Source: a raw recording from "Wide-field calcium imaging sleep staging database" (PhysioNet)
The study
A collection of GCaMP recordings from 12 mice, made at 16.81 Hz and divided into 10 s epochs that the authors scored as wake, NREM sleep, REM sleep or artefact. It pairs cortex-wide calcium imaging with sleep staging.

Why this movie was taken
It is one minute of one recording of many, from mouse Ms11. The minute was picked to hold a change of state if there was one; the authors scored all six epochs awake. It was not chosen for any event and may be uneventful. It is a single view of the whole dorsal cortex, front apparently up, in live widefield GCaMP imaging (brighter when calcium rises); single cells are not resolved. Mid-grey is baseline, white +1.2%, black -1.2%; outside the brain is black. One contrast is used throughout, set for this movie alone. The whole-brain mean appears to have been removed, so shared slow waves are hidden and regions can look opposed. There are 504 frames from 0 to 60 s (about 0.12 s apart), each the mean of 2, enlarged 4-fold. Scale is not recorded. No stimulus is mentioned; the exact GCaMP line is not given.

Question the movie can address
How does relative calcium signal vary across the dorsal cortex, in place and time, during this minute?

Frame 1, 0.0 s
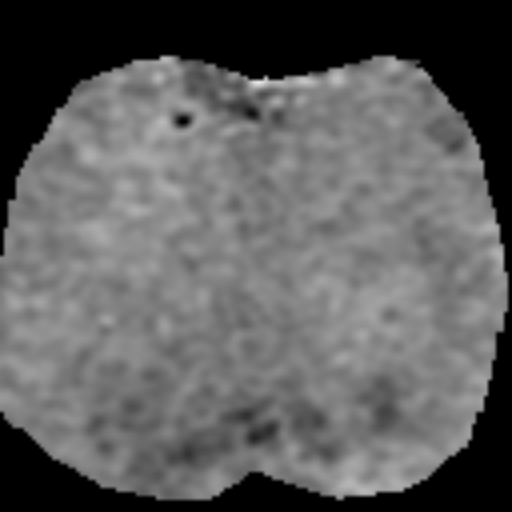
The dorsal cortex of an awake mouse lies in view, both hemispheres meeting at the midline, with frontal and motor areas presumably anterior, somatosensory areas lateral, and retrosplenial and visual areas posterior. When neurons fire, calcium enters through voltage-gated channels and binds GCaMP, which brightens. Each point pools many cell bodies and their tangled axons and dendrites, so the signal follows local population activity over tenths of a second or longer. In other work, matching areas of the two hemispheres often rise and fall together, probably through callosal and shared thalamic input; barrel cortices do so mainly in quiet wakefulness and decouple during whisking (PMC8253780). Neuromodulators set the overall wake or sleep pattern. The recording asks how this activity is distributed when nothing is presented to the animal.

At this moment most of the cortex sits close to baseline, with only faint, fine mottling and no strong regional activation. Posterior cortex near the midline, probably retrosplenial and medial visual areas, is modestly below the rest in patches on both sides. Because the brain-wide mean appears to be removed, this means less active than average, not necessarily silent. The small, very dark frontal spot recurs in the same place in other recordings of this mouse, so it is probably a fixed blemish in the window or skull rather than neurons; the midline contrasts are more likely vessels, haemodynamics or slight brain movement. One frame cannot confirm wakefulness; that comes from the authors' scoring.

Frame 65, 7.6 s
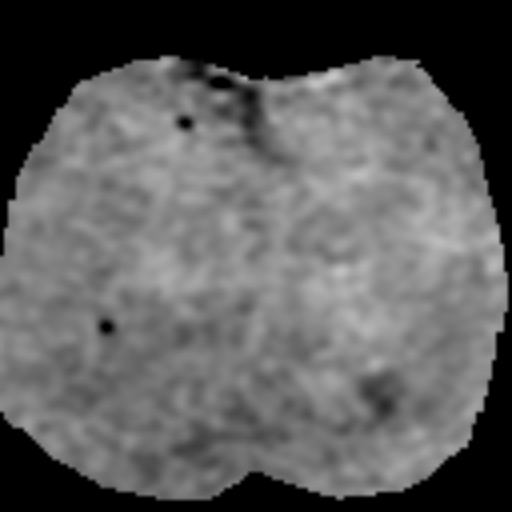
The awake cortex shifts its balance between front and back, with one brief rise that passes from frontal to lateral areas. Near 2.5 s and again near 5.1 s, posterior cortex on both sides, probably visual, retrosplenial and neighbouring parietal areas, falls below the brain mean while frontal and motor cortex rises slightly above it. Between these dips, medial frontal cortex rises on both sides by up to 0.4% at about 3.0 s, right medial parietal cortex follows at about 3.2 s, and right lateral, probably somatosensory, cortex is highest near 3.6 s. The contrast nearly flattens at 3.8 s and is weaker by 7.6 s. Frontal populations could recruit sensory ones through corticocortical axons, as motor cortex does during movement, but behaviour is not shown. The two-sided dips suggest shared callosal, thalamic or arousal-related input. With the mean removed, an anterior rise alone could make posterior areas look depressed.

One posterolateral patch, probably in right visual cortex if the view is not mirrored, is already faintly low at the start, deepens from about 4.5 s and stays low to 7.6 s without a partner opposite. Its fixed place and outline favour blood absorbing light, or a blemish, over local silencing. The dark frontal midline streak at 6.3 to 7.6 s follows a vessel-like course, so venous blood or slight movement explains it better than neurons.

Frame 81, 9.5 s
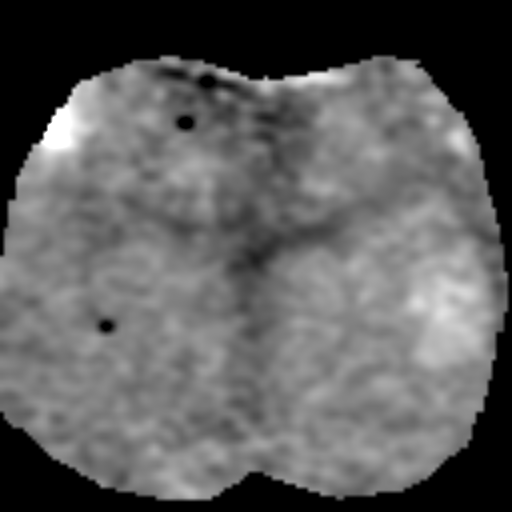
Activity rises relative to the rest of the cortex in lateral parietal cortex of one hemisphere, probably somatosensory areas on the right if the view is not mirrored. The rise begins near 8.0 s and spreads over much of that parietal region by 8.9 s, with only a weak, more medial partner opposite. It weakens at about 9.1 to 9.2 s, is broad again at 9.4 s, and contracts to a lateral patch by 9.5 s, where the signal reaches its highest value, about 0.65% above the mean. Two closely spaced volleys of thalamic input, each spread by local excitatory connections, would fit. Barrel or neighbouring sensory cortex responding to whisker or body movement is a guess. The earlier posterior deficit has mostly evened out, and the low posterolateral patch is faint by 9.2 s.

At 9.5 s the dark midline and its side branches resemble the sagittal sinus with tributaries, or skull sutures; the branches leave the midline roughly where bregma would lie. With the saturated lateral frontal rim that appears at 8.9 s, nearly vanishes at 9.2 s and returns, they suggest slight brain movement or blood-volume change. The posterior edge also brightens at 9.0 to 9.2 s, so the brief weakening between the two rises, and some of the hemispheric asymmetry, may not be neuronal.

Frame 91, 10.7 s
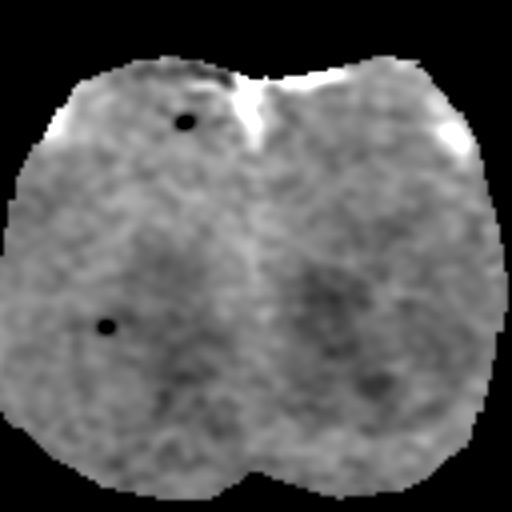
The lateral parietal response dies away, and a two-sided posterior dip returns. The patch of probable somatosensory cortex fades steadily from 9.5 s and is barely above its surroundings by 10.5 s. This decline over about a second fits falling population firing, with neurons clearing calcium and GCaMP releasing it; the sensor's own decay may lengthen it.

Then, between 10.5 and 10.7 s, medial parietal and neighbouring visual cortex drops below the mean in both hemispheres, more strongly on the right. Such a fast, paired onset suggests shared input, such as thalamic or arousal-related drive, being withdrawn. With the mean removed, a rise elsewhere could contribute. It resembles the dips at 2.5 and 5.1 s, but here the midline strip is spared.

The branching midline pattern fades by 10.4 s, while the frontal midline turns strongly bright from 9.9 s. This reversal along the probable sinus supports brain movement or changing blood volume rather than frontal firing, and movement could also exaggerate the posterior dip.

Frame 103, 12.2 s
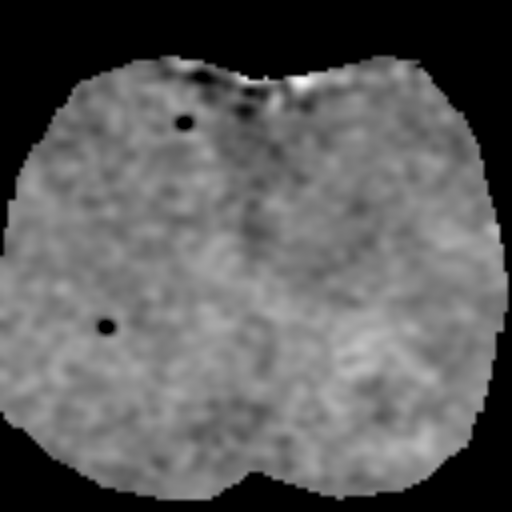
The posterior dip breaks up in stages, and the front-back balance then weakly reverses. Medial parietal cortex returns first, nearly level with its surroundings by 11.2 s. Probable visual and retrosplenial cortex, mainly in the left hemisphere, is then lowest at 11.2 to 11.5 s, along with a lateral area on the right, and both mostly level out by 11.9 s. Parietal populations probably regain drive before posterior ones, so the shared withdrawal suggested earlier does not lift everywhere at once. With the mean removed, changes elsewhere could shift this sequence.

By 12.2 s right parietal cortex sits slightly above the mean while medial frontal cortex falls below it. The parietal rise may be renewed local firing, but the frontal dip follows the midline as the bright signal there and at the lateral rims disappears, so blood volume or movement may contribute.

The small right posterolateral patch is back in its earlier place from 10.7 to 11.9 s, outlasting the parietal dip; this favours a vessel over local silencing.

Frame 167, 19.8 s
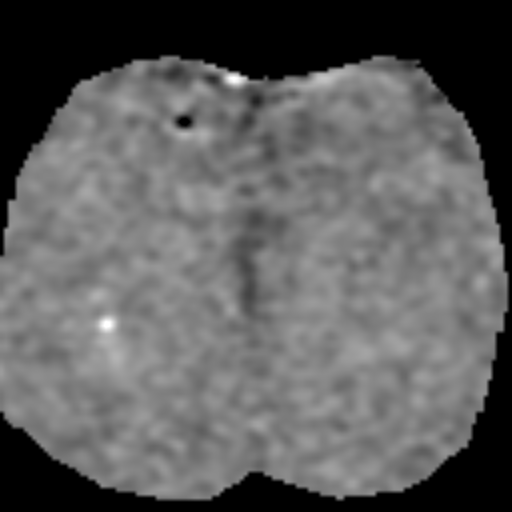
Posterior and lateral cortex of the right hemisphere goes through a second, larger episode of relative activation, after which its lateral part swings below the brain mean. By 13.5 s the parietal rise seen earlier has strengthened, unsteadily, and reached probable visual cortex, while a more lateral area stays below the mean. By 14.7 s that area has joined in, and much of the posterior and lateral hemisphere is raised, with a weaker rise opposite. The lateral part is highest near 15.2 s, the response weakens by 16.0 s, mainly to a lateral patch, and it is nearly gone by 17.0 s. Sequential recruitment through thalamic and corticocortical input would fit, as would a bout of sensation or movement.

The same right lateral, probably somatosensory, cortex then falls about 0.4% below the mean, lowest near 17.7 s, and recovers by about 19 s while medial parietal cortex stays near the mean and the left hemisphere shows no partner. Inhibition recruited by the burst, or thalamic drive withdrawn from these populations alone, could produce it.

The dark midline and its side branches return strongest near 14.7 s, as they did near 9.5 s, and the frontal midline again turns bright afterwards, at 16.5 to 18 s. Blood and movement remain possible, but so does a hidden cortex-wide rise, if simple subtraction pushes weakly fluorescent sinus or suture regions below zero. A faint right parietal rise at 18.5 s has evened out by 19.8 s.

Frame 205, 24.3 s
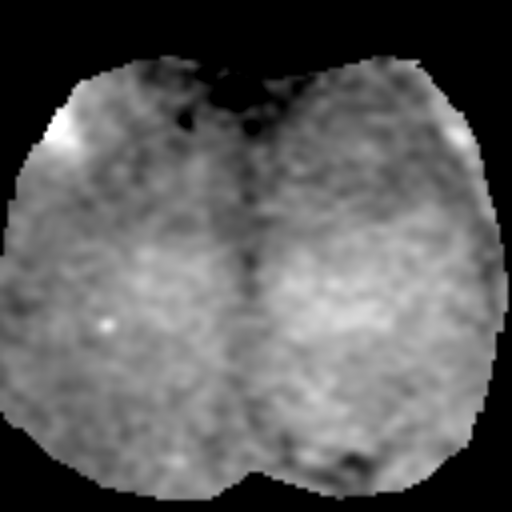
Parietal cortex activates twice relative to the brain mean, with a lateral response and a dip between. At 20.5 s parietal and neighbouring visual areas rise on both sides, more on the right. By 21.4 s only a right lateral patch, probably somatosensory, remains, and it lasts to about 22.8 s. This is the third broad rise to shrink to lateral cortex, as near 9.5 and 16.0 s, so those populations probably fire longer or receive later input.

Right medial parietal and visual cortex then sinks below the mean by 23.6 s, while lateral areas on both sides are slightly raised. By 24.3 s this reverses within 0.7 s: parietal cortex rises on both sides, again more on the right, and frontal cortex falls. Shared thalamic or arousal drive, or sensation during movement, could recruit it. However, the saturated frontolateral rims, black frontal midline and new dark posterior spot appear together, so brain displacement or blood probably contributes to this last change.

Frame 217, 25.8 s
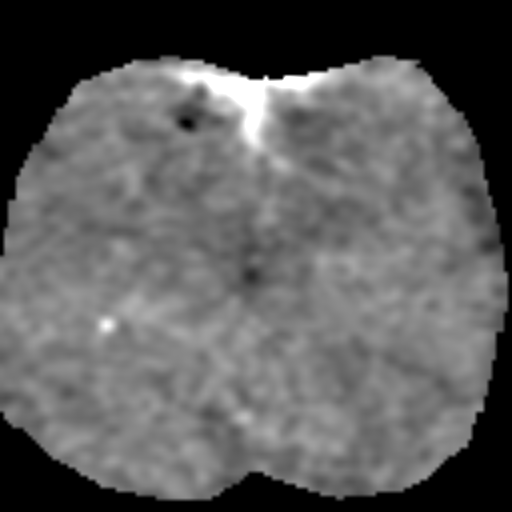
The right posterior hemisphere completes another burst of activity relative to the brain mean. From 24.3 to 24.8 s the rise spreads from medial parietal cortex into lateral, probably somatosensory, cortex, with a weaker rise opposite. It stops at an oblique anterior edge that stays in place until about 25.3 s, perhaps the somatosensory-motor border, so excitation probably recruits connected sensory areas more than motor cortex, though a suture or vessel there could sharpen the edge. The rise keeps growing after the dark posterior spot fades, so displacement alone explains it less well than the last note suggested.

Decline begins by 25.0 s. Lateral cortex again stays raised longest, to about 25.3 to 25.5 s, and little remains by 25.8 s as drive falls and calcium is cleared.

The frontal midline turns from dark to saturated bright as this happens, the third such reversal after a lateral or posterior rise. Blood or movement linked to the bout, or a subtracted cortex-wide wave, fits better than frontal firing.

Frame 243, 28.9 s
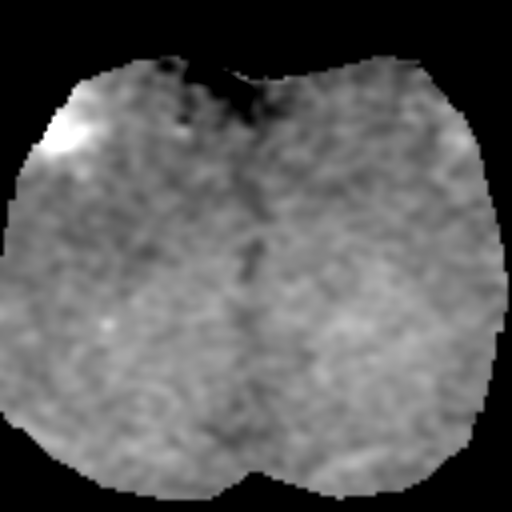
Parietal and visual cortex drops below the brain mean after its burst, then swings back toward a weak rise. The dip starts medially on both sides at 26.2 s, stronger on the right, and is deepest and broadest at 26.8 s. By 27.3 s the left side is recovering and the low region centres on right lateral, probably somatosensory, cortex, where a remnant lasts to 27.8 s. Lateral cortex thus lags in a dip as it did in the rises, which favours later input or a spreading wave over simply longer firing. Withdrawn thalamic or arousal drive, or post-burst inhibition, could lower activity.

The posterior midline strip is relatively raised during the dip and dark by 28.9 s as posterior cortex rises on both sides. That opposition would fit a subtracted cortex-wide wave, though blood volume could also produce it. The frontal midline turning black and the abrupt, mostly left-sided frontolateral saturation at 28.9 s suggest movement or blood more than local firing.

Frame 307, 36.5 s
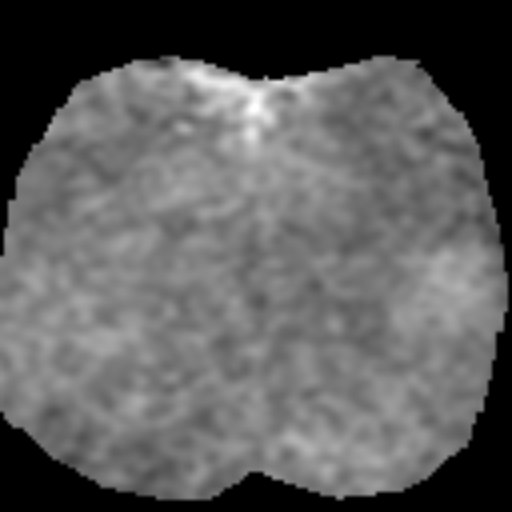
The cortex quiets, then settles into a pattern in which lateral cortex is favoured over the posterior midline. The weak posterior rise has evened out by 30.2 s, and activity stays nearly uniform at 31.4 s. At 32.7 s, matching parietal patches rise in both hemispheres while probable retrosplenial cortex falls below the mean. Callosal or shared thalamic input could pair them.

From about 34.6 s right lateral, probably somatosensory, cortex rises to about 0.4% above the mean, close to its earlier bouts, peaks near 36.0 s and is fading at 36.5 s; the left side is only diffusely raised. In other work, barrel cortices of the two hemispheres decouple during whisking (PMC8253780), so this largely one-sided rise could mean whisking or movement, which is a guess. Paired medial frontal patches, perhaps secondary motor cortex, are also faintly raised at 35.2 s. Right medial parietal cortex is already slipping below the mean by 36.5 s.

The left frontolateral saturation is gone by 30.2 s but flashes again at 35.5 to 35.9 s, as the posterior edge turns black and then bright, so displacement explains both better than firing. The frontal midline turns bright from 36.4 s, shortly after the lateral rise, as it did near 10.0, 16.5 and 25.4 s. A delay of this kind suggests a blood response or movement tied to the bout.

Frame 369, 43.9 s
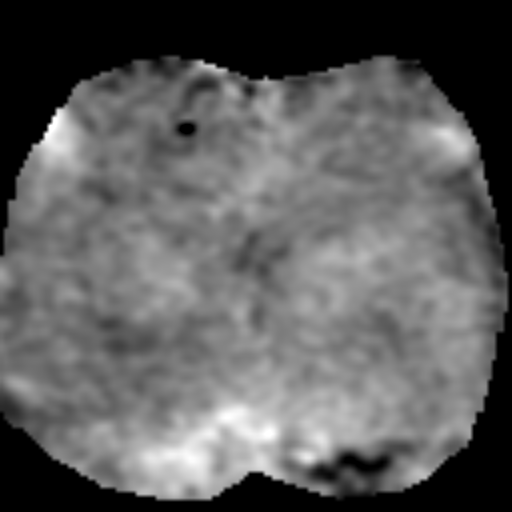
Parietal and lateral cortex drops into a strong two-sided dip, and its parts then recover and rise in turn. Right medial parietal cortex sinks from about 36.7 s, and by 37.6 s medial parietal and neighbouring visual cortex is low on both sides, reaching about 0.5% below the mean on the right, where the low region extends into lateral, probably somatosensory, cortex and stops at an oblique anterior edge. The medial parts ease within about 0.2 s, but the right lateral part is lowest near 37.8 s and low until about 38.5 s, so it again lags. Shared thalamic or arousal drive withdrawn and then restored, reaching lateral cortex later, would explain this.

Right visual and posterior parietal cortex is then modestly raised from about 38.3 to 39.9 s, with a weaker partner opposite. A dip of medial parietal cortex on both sides at 40.2 s lasts only about 0.2 s. By 41.4 s most of the right parietal and lateral cortex is raised, and by 42.7 s the strongest part is lateral, highest near 43.1 s.

The midline darkens most at 41.4 to 42.7 s, which would fit a subtracted cortex-wide wave, though its slow course leaves room for blood volume. At 43.9 s parietal cortex is modestly raised on both sides. The saturated posterior edge beside a black patch, with bright frontolateral rims and a black frontal spot, looks like brain displacement, so a visual or retrosplenial burst cannot be inferred.

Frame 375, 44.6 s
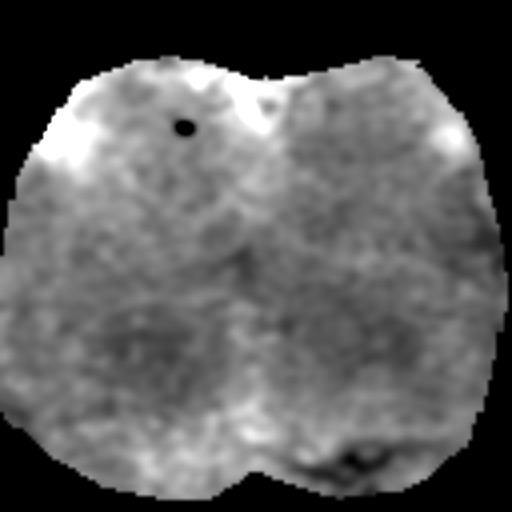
Parietal cortex finishes its rise and posterior cortex swings below the brain mean on both sides, so the front-back balance reverses within about half a second. The paired rise is clearest at 44.0 s, stronger on the right. It fades on the left by 44.3 s and lingers faintly on the right to 44.4 s. By 44.6 s matching low areas occupy medial parietal and probable visual cortex, sparing the midline, as in the dip at 10.7 s. Shared thalamic or arousal drive being withdrawn, or inhibition after the rise, would fit. A raised frontal average could deepen the dip through mean subtraction.

The posterior edge loses its brightness and the black patch there expands at 44.0 s, then shrinks, too abruptly for calcium clearance; this supports brain displacement. The frontolateral rims stay saturated and the frontal midline brightens by 44.6 s, so movement or blood may still add to the front-back contrast.

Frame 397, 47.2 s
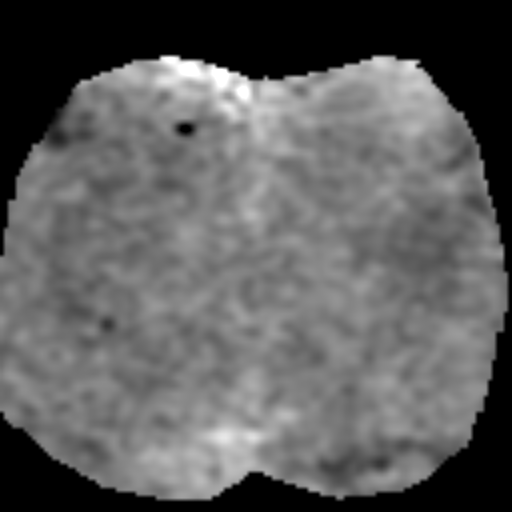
Posterior cortex stays below the brain mean for about two seconds, and the dip moves laterally in the right hemisphere before lifting. It eases slightly at 45.1 s and returns in medial parietal and probable visual cortex on both sides by 45.4 s. By 45.9 s it is deepest on the right and has joined a low area in lateral, probably somatosensory, cortex. The medial parts recover by 46.8 s, leaving a lateral remnant that is faint at 47.2 s. Lateral cortex lags again, as after 26.8 s, consistent with shared drive returning there later or with inhibition outlasting it.

At 46.4 s the right-sided dip ends at an oblique anterior edge resembling the one that bounded the rise near 24.8 s. An areal border would limit both, though a suture or vessel could sharpen it.

The midline is raised while parietal cortex is low and fades as it recovers, as a subtracted cortex-wide fall would produce. The left frontolateral rim turns from saturated to dark by 46.4 s, more likely movement or blood than local silencing.

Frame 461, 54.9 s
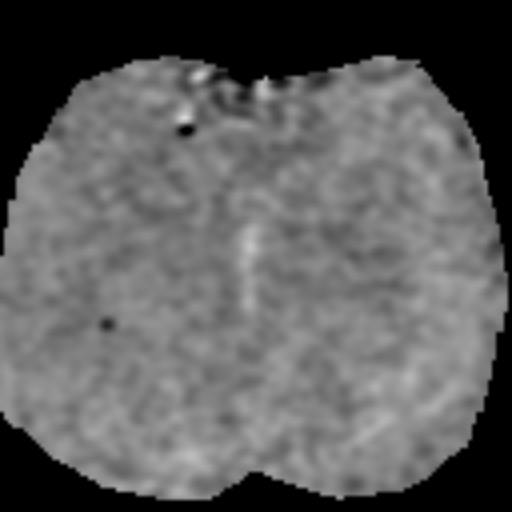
The right lateral cortex, probably somatosensory, becomes relatively active, parietal cortex drops into another two-sided dip, and weak paired rises follow. Right medial parietal cortex is slightly raised from about 48 s; the lateral rise is faint at 48.5 s, alongside a small patch in probable lateral visual cortex, and highest near 49.4 s. Parietal cortex then sinks from about 50 s, and by 50.9 to 51.1 s parietal and lateral cortex is well below the brain mean on the right, more weakly so on the left. Shared thalamic or arousal drive being withdrawn, or inhibition, could lower it; a raised frontal average may deepen it. The right lateral part is lowest at about 51.6 s and only a faint remnant is left by 52.4 s, again a lateral lag.

Parietal and visual cortex then rises weakly on both sides at 52.7 s and again between about 54.0 and 54.8 s, with right lateral cortex joining the second rise. Central areas beside the midline dip between them, mainly on the right. Matched onset in the two hemispheres favours shared input over local firing. Only a faint right lateral rise is left at 54.9 s.

The whole midline is raised during the dip, as a subtracted cortex-wide fall would produce. However, a short central segment stays raised at 52.4 and 54.9 s while surrounding cortex is nearly level, so blood volume or movement along the sinus probably contributes too. The right posterior edge's switch from black to bright between 48.5 and 49.7 s favours displacement over visual firing.

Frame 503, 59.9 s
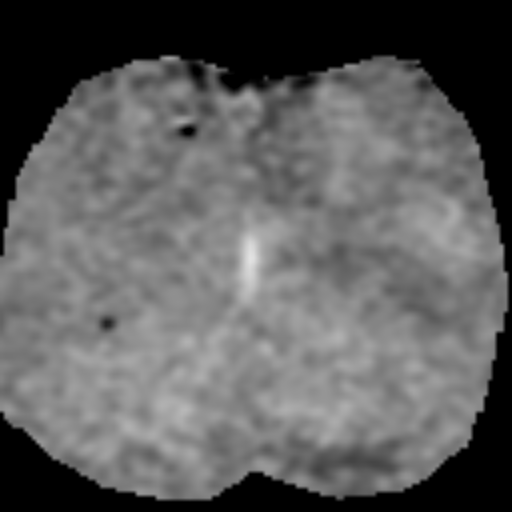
The awake cortex ends the minute with weak, shifting regional activity, including one more posterior dip, rather than another large burst. At 55.1 s parietal and visual areas rise on both sides; at 55.7 s a weaker rise remains while central areas beside the midline, probably motor or limb somatosensory cortex, dip, more on the right. Shared thalamic or arousal drive could pair the hemispheres. This evens out by 57.4 s, except for a left posteromedial patch, probably visual or retrosplenial.

Right anterolateral cortex, perhaps motor and anterior somatosensory, is then raised at 58.2 to 59.0 s with only a weaker counterpart opposite. At the same time, from about 58.3 to 58.8 s, parietal and visual cortex drops below the mean, about 0.3% on the right and less on the left, and right lateral cortex is lowest near 59.3 s, so the dip again reaches or leaves lateral cortex last. Anterior recruitment and posterior withdrawal may be one shift of drive toward the front, though mean subtraction alone could link them. By 59.9 s the anterolateral rise has shrunk to a lateral patch, an oblique low band lies behind it, probably the remnant of the dip, and posterior cortex rises modestly on both sides.

The central midline brightens steadily over the last three seconds and is brightest now, although posterior cortex is also raised. Mean subtraction alone therefore explains this segment poorly, and blood or movement is likelier. The right posterior edge's darkening with the frontal midline at 59.0 s also suggests displacement or blood.

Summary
Cortical neurons share thalamic, callosal and neuromodulatory input; when local populations fire, calcium enters and GCaMP brightens. During this awake minute, parietal and posterior cortex repeatedly rose above and fell below the brain mean, each swing lasting from under a second to a few seconds, between near-uniform pauses. Paired posterior dips came near 2.5, 5.1, 10.7, 26.8, 37.6, 44.6 to 45.9, 51.0 and, weakly, 58.5 s. Parietal rises came near 3.6, 8.9 to 9.4, 13.5 to 15.2, 20.5, 24.3 to 24.8, 41.4 and 44.0 s, usually stronger on the right, with weaker partners opposite; small paired rises followed at 52.7 and 54.0 to 55.1 s. Right lateral, probably somatosensory, cortex swung most, with highs near 9.6, 15.2, 22.0, 24.8, 36.0, 43.1 and 49.4 s, and it alone dipped at 17.7 s. Activity was most even near 18 to 20 s, 30 to 34 s and after 52 s. Shared drive that waxes and wanes would explain the pairing; in other work barrel cortices decouple during whisking (PMC8253780), so the one-sided lateral swings may reflect whisking or movement, but no behaviour is shown. The frontal midline, frontolateral rims and posterior edge changed too sharply for calcium alone, so blood or brain movement probably contributed there.

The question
The movie answers this partly. Relative signal varies most, outside the artefact-prone edges, in parietal, lateral and visual cortex, over roughly 0.2 to 3 s. Medial parietal cortex is well paired across hemispheres (correlation about 0.8), lateral cortex poorly (about 0.3). At 44.6 s paired posterior areas are low; at 12.2 s the right parietal area is slightly raised; at 25.8 s a burst has just ended and little regional difference remains; at 59.9 s right anterolateral cortex is raised ahead of an oblique low band left by a posterior dip. The 0.0 s frame is almost flat. Absolute activity and shared waves cannot be judged because the mean appears removed, area names are inferred, and this record does not say whether blood was corrected for; earlier work with a similar set-up divided by a green reflectance reference and regressed out the global signal (PMC5648115). Six awake epochs give no comparison with sleep.

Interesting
1. Right lateral cortex changes about 0.5 s after medial parietal cortex, in the 24.4 s rise and in dips (26.8, 37.5, 45.4, 51.0, 58.7 s). This could mean later input or a medial-to-lateral wave. Moderate confidence in the pattern here, low in the cause or generality: over three other recordings of this mouse the two areas change mostly together. Test: compare the delay with whisker and body video, over many recordings.

2. A rise at 24.8 s and dips at 37.6 and 46.4 s all stop at the same oblique anterior edge, which follows the dark side branch seen at 9.5 s and recurs in other recordings of this mouse. An areal border, perhaps somatosensory to motor, could limit both excitation and its withdrawal, but a coronal suture or vessel along that line could mark it. Low to moderate confidence in an areal border. Test: register to an atlas, map whisker and limb responses, and overlay vessels.

3. The frontal midline turns bright after each of the six largest right lateral rises (from 10.0, 16.5, 25.4, 36.4, 44.3 and 50.6 s), about 1.5 s behind them on average. A blood response, perhaps overcorrected, or movement tied to each bout could do this. The central midline often opposes parietal cortex, which could betray a hidden cortex-wide wave, but the opposition is weak (correlation about -0.4), nearly absent in two other recordings of this mouse, and fails at 59.9 s. Moderate confidence in the delay, low in the hidden wave. Test: restore the mean, compare with reflectance imaging and track motion.

